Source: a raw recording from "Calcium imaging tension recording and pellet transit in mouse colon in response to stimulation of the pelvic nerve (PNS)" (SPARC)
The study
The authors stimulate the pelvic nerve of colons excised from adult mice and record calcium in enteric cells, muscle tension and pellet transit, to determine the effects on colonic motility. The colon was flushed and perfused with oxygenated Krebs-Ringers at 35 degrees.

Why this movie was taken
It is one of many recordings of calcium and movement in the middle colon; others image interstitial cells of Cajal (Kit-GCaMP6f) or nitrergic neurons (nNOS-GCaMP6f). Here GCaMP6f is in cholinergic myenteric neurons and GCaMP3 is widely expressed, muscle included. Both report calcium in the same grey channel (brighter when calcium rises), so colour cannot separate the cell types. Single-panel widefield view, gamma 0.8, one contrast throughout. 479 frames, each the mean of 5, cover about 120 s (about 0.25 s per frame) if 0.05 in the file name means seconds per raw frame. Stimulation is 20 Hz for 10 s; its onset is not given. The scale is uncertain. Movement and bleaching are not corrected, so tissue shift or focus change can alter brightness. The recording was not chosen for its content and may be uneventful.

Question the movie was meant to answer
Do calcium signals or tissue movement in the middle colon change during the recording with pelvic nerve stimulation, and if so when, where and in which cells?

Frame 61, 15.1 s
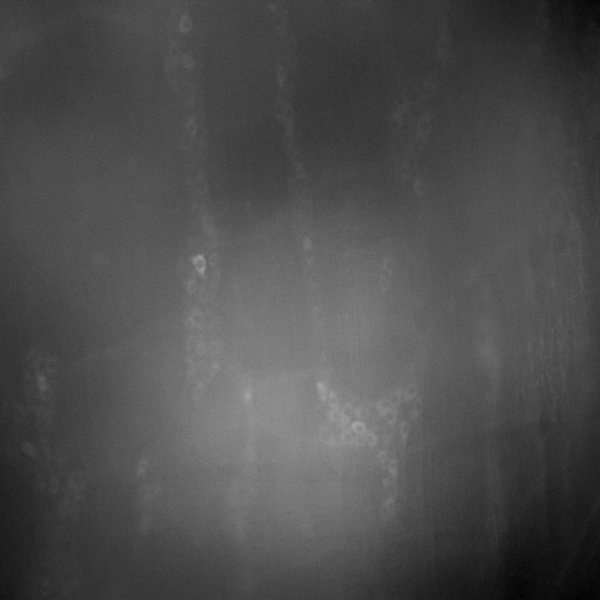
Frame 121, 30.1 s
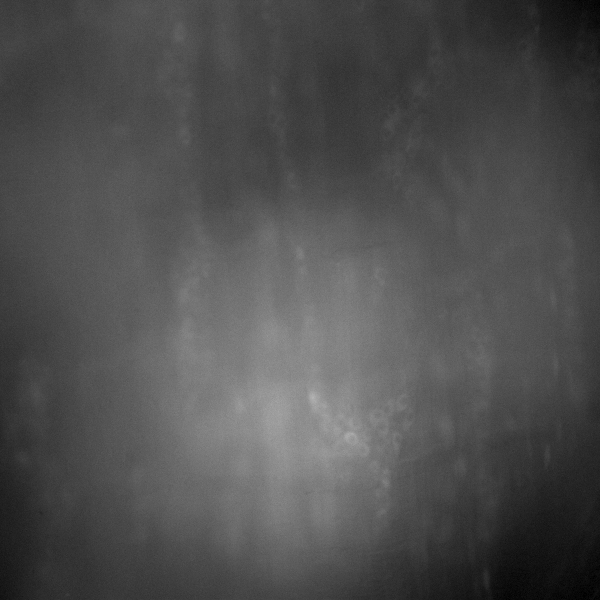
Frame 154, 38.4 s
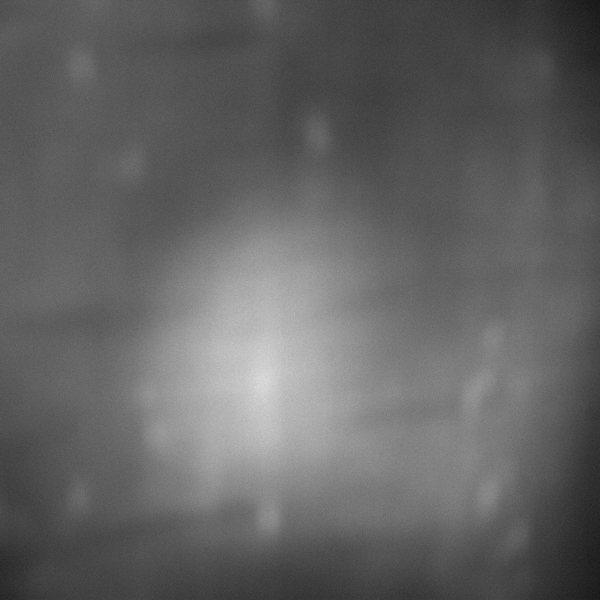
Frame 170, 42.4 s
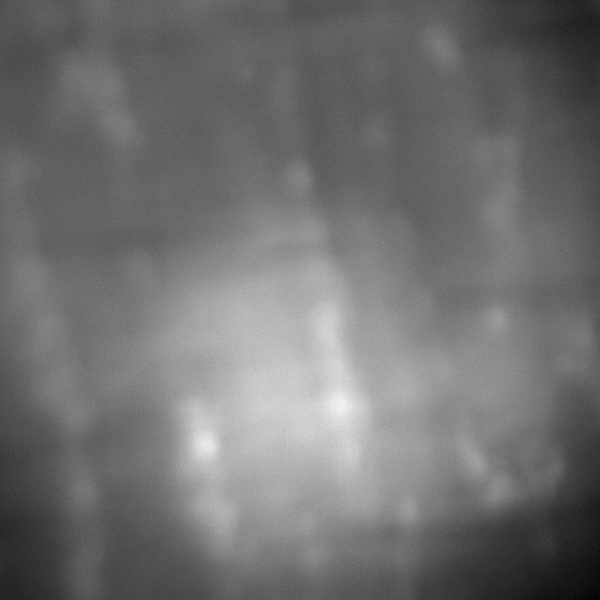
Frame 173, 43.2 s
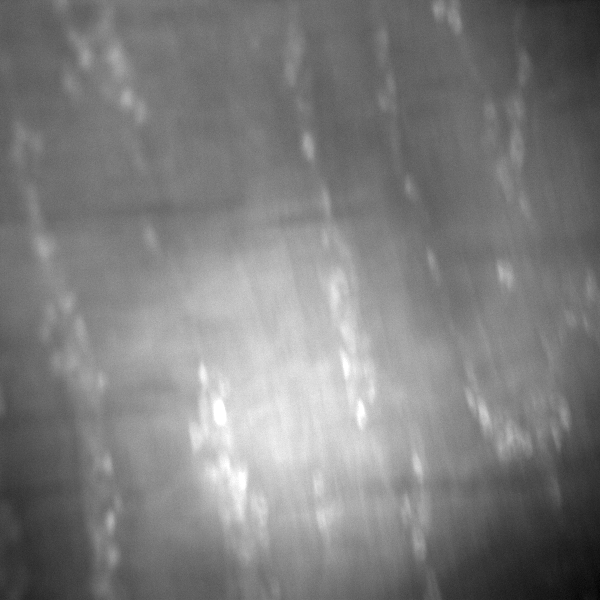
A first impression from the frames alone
The slow phasic rhythm may keep its phase through the large contraction instead of being reset. The notes time waves near 3.5, 9.8, 16, 22 and 28.4 s, and the flank lights on schedule near 34.5 s. Continuing that roughly 6.2 s beat predicts waves near 47, 53, 72, 78, 84, 90, 96.5, 103 and 109 s. Sweeps inside the contraction come near 48 and 52 s. Resumed waves come near 71.3, 77.6, 84, 90, 96.4, 102.5 and 108.3 s, all within about 1 s of prediction. An interstitial-cell pacemaker that keeps running while nerve-driven calcium dominates the muscle would explain this. The notes mention only the returning interval, not the phase. Chance agreement within a second is not rare in a 6 s cycle, and the extrapolation error over seven cycles is about as large as the mismatch, so several recordings are needed.

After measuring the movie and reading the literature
Colon waves return with a changed sweep
After a large contraction in a mouse colon, the slow muscle waves returned at about their old pace but crossed the view with less delay, so they matched their old schedule at one edge only and cannot be said to have kept their phase.

The tests needed to decide between a rhythm that kept its phase and one that was reset cannot be run here: stimulus timing is not varied and there is no unstimulated recording. The extrapolation that could be run came out against the finding.

Before the contraction the muscle lights in regular sweeps, every 6.21±0.03 s at the right edge. They return from about 71 s. At the right edge six waves fall within -0.4 to +1.0 s of the extrapolated beat; at the centre they are 1.4-2.3 s early and on the left up to half a cycle early. Even this depends on the period: 6.0 s would 'keep' the left edge, 6.21 s the right, 6.4 s neither. What does not depend on it is that the left moved about 1.5 s earlier than the right, so at most one place can have kept phase. The first reader mixed times from different places; with that freedom 45% of arbitrary shifts would pass.

The cause is a changed sweep. The crossing delay was 2.4-2.9 s in 5 of 5 waves before and 1.7 s or less in 7 of 7 after, in brightness; texture agrees. 22_0602, which swept the other way, changed likewise, 2.3-2.8 s in 4 waves and 0.5-2.0 s in 8. 22_0607 changed direction but on three waves after and with settings-dependent fits; 22_0606 was nearly flat from the start. Against a general rule, Kit movie 22_0520 lost synchrony instead. Drift is a live rival, since the delay went on changing after the contraction in main, and prediction fails by over a second in undisturbed stretches of 22_0602 and 22_0520.

Frames averaged over 0.25 s cannot create shifts of 1.5 s, there is no projection, and reading a neighbouring strip changes the result by under 0.1 s. Blur does prevent counting waves between 37 and 70 s, and widefield light mixes depths.

Interstitial-cell calcium kept beating through the response in 22_0520, with a disturbed beat at 31-39 s and a later dislocation. That makes a pacemaker that runs on plausible; whether it drives the muscle in the main movie is inferred.

The nearest paper opened, PMC12163215, shows vagal stimulation altering speed and direction of gastric slow waves; PMC3618275 shows ripples following rat colon contractions in either direction. Only the setting is left as new. The record reports nothing on it.

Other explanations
Probabilities overlap.

1. Pacemaker keeps phase everywhere (first reader): against, the crossing delay changed by about 1.5 s, so left and right cannot both have kept it. About 0.05. Kept locally at the right edge: not excluded, not testable (T-dependent). About 0.15.

2. Full reset by the contraction: for, first returning waves at about 71-73 s in main and 22_0602, but 68.5 s in 22_0606. Untestable: onset not given and not varied, so reset and retention predict nearly the same times. About 0.25.

3. Ordinary drift: fitting four undisturbed post waves and predicting on fails by 1.0-1.5 s after 3-4 waves in 22_0602 strips 4-7 and 1-2 s after 3-6 waves in 22_0520, while main's left and centre strips hold to 0.3 s for three waves. In main the delay goes on changing through 70-110 s, which also fits drift. About 0.35.

4. Movement, focus or averaging: tissue shifts and blurs at 35-70 s. Reading a strip up to one sixth of the field away changes the right-edge shift by under 0.1 s; texture gives the same delays. About 0.05 as the whole explanation of the delay change.

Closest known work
NEAREST: PMC12163215 (passages opened). Rat vagus stimulation creates ectopic gastric slow-wave pacemakers, changes frequency and speed, disrupts propagation in 6 of 6 and fully reverses it in 2 of 6 animals, reverting about 34 s after; it cites an in vitro 'pacemaker shift'. Same: extrinsic nerve stimulation and altered slow-wave speed and direction. Differs: stomach, electrical mapping, mostly during stimulation. Left as new: only the setting, muscle calcium waves in mouse colon after pelvic nerve stimulation.

PMC3618275 (passages opened): rat colon ripples ride on long distance contractions, follow them for 30-60 s at larger amplitude, and travel either way. Differs: diameter maps, no phase in the passages read.

PMC7806270 (passages opened): submucosal ICC in mouse colon fire at about 15 per min and pace muscle. Differs: no pelvic nerve or large contraction in the passages read.

PMC7494877 (passages opened): wave dislocations among small-intestine oscillators, as seen in 22_0520. Differs: no nerve stimulation.

PMC4740389 (not opened, abstract opening): weakly coupled ICC oscillator model.

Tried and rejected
Whole-frame mean: waves cross the field and smear it. Texture for counting waves inside the contraction: confounded by focus. Cross-correlation lags at 95-117 s in main: near the search limit, r 0.3-0.5, replaced by the per-wave plane fit. One texture lag for main at 80-100 s (1.4 s, r=0.21) disagreed with brightness (0.3 s); the per-wave texture fit gives 0.7, 0.3, -0.4 s for the waves at 84-96 s. The 22_0607 result changes with detrending because one wave before the contraction is fitted differently. A pooled circular test was not run: too few clean post waves and stimulus timing not varied. Whole-field flicker at 57-67 s not pursued. Rank tests treat waves in one movie as independent, which they are not, so the p values describe single movies only. nNOS movies and one Kit movie not opened (five-movie limit).

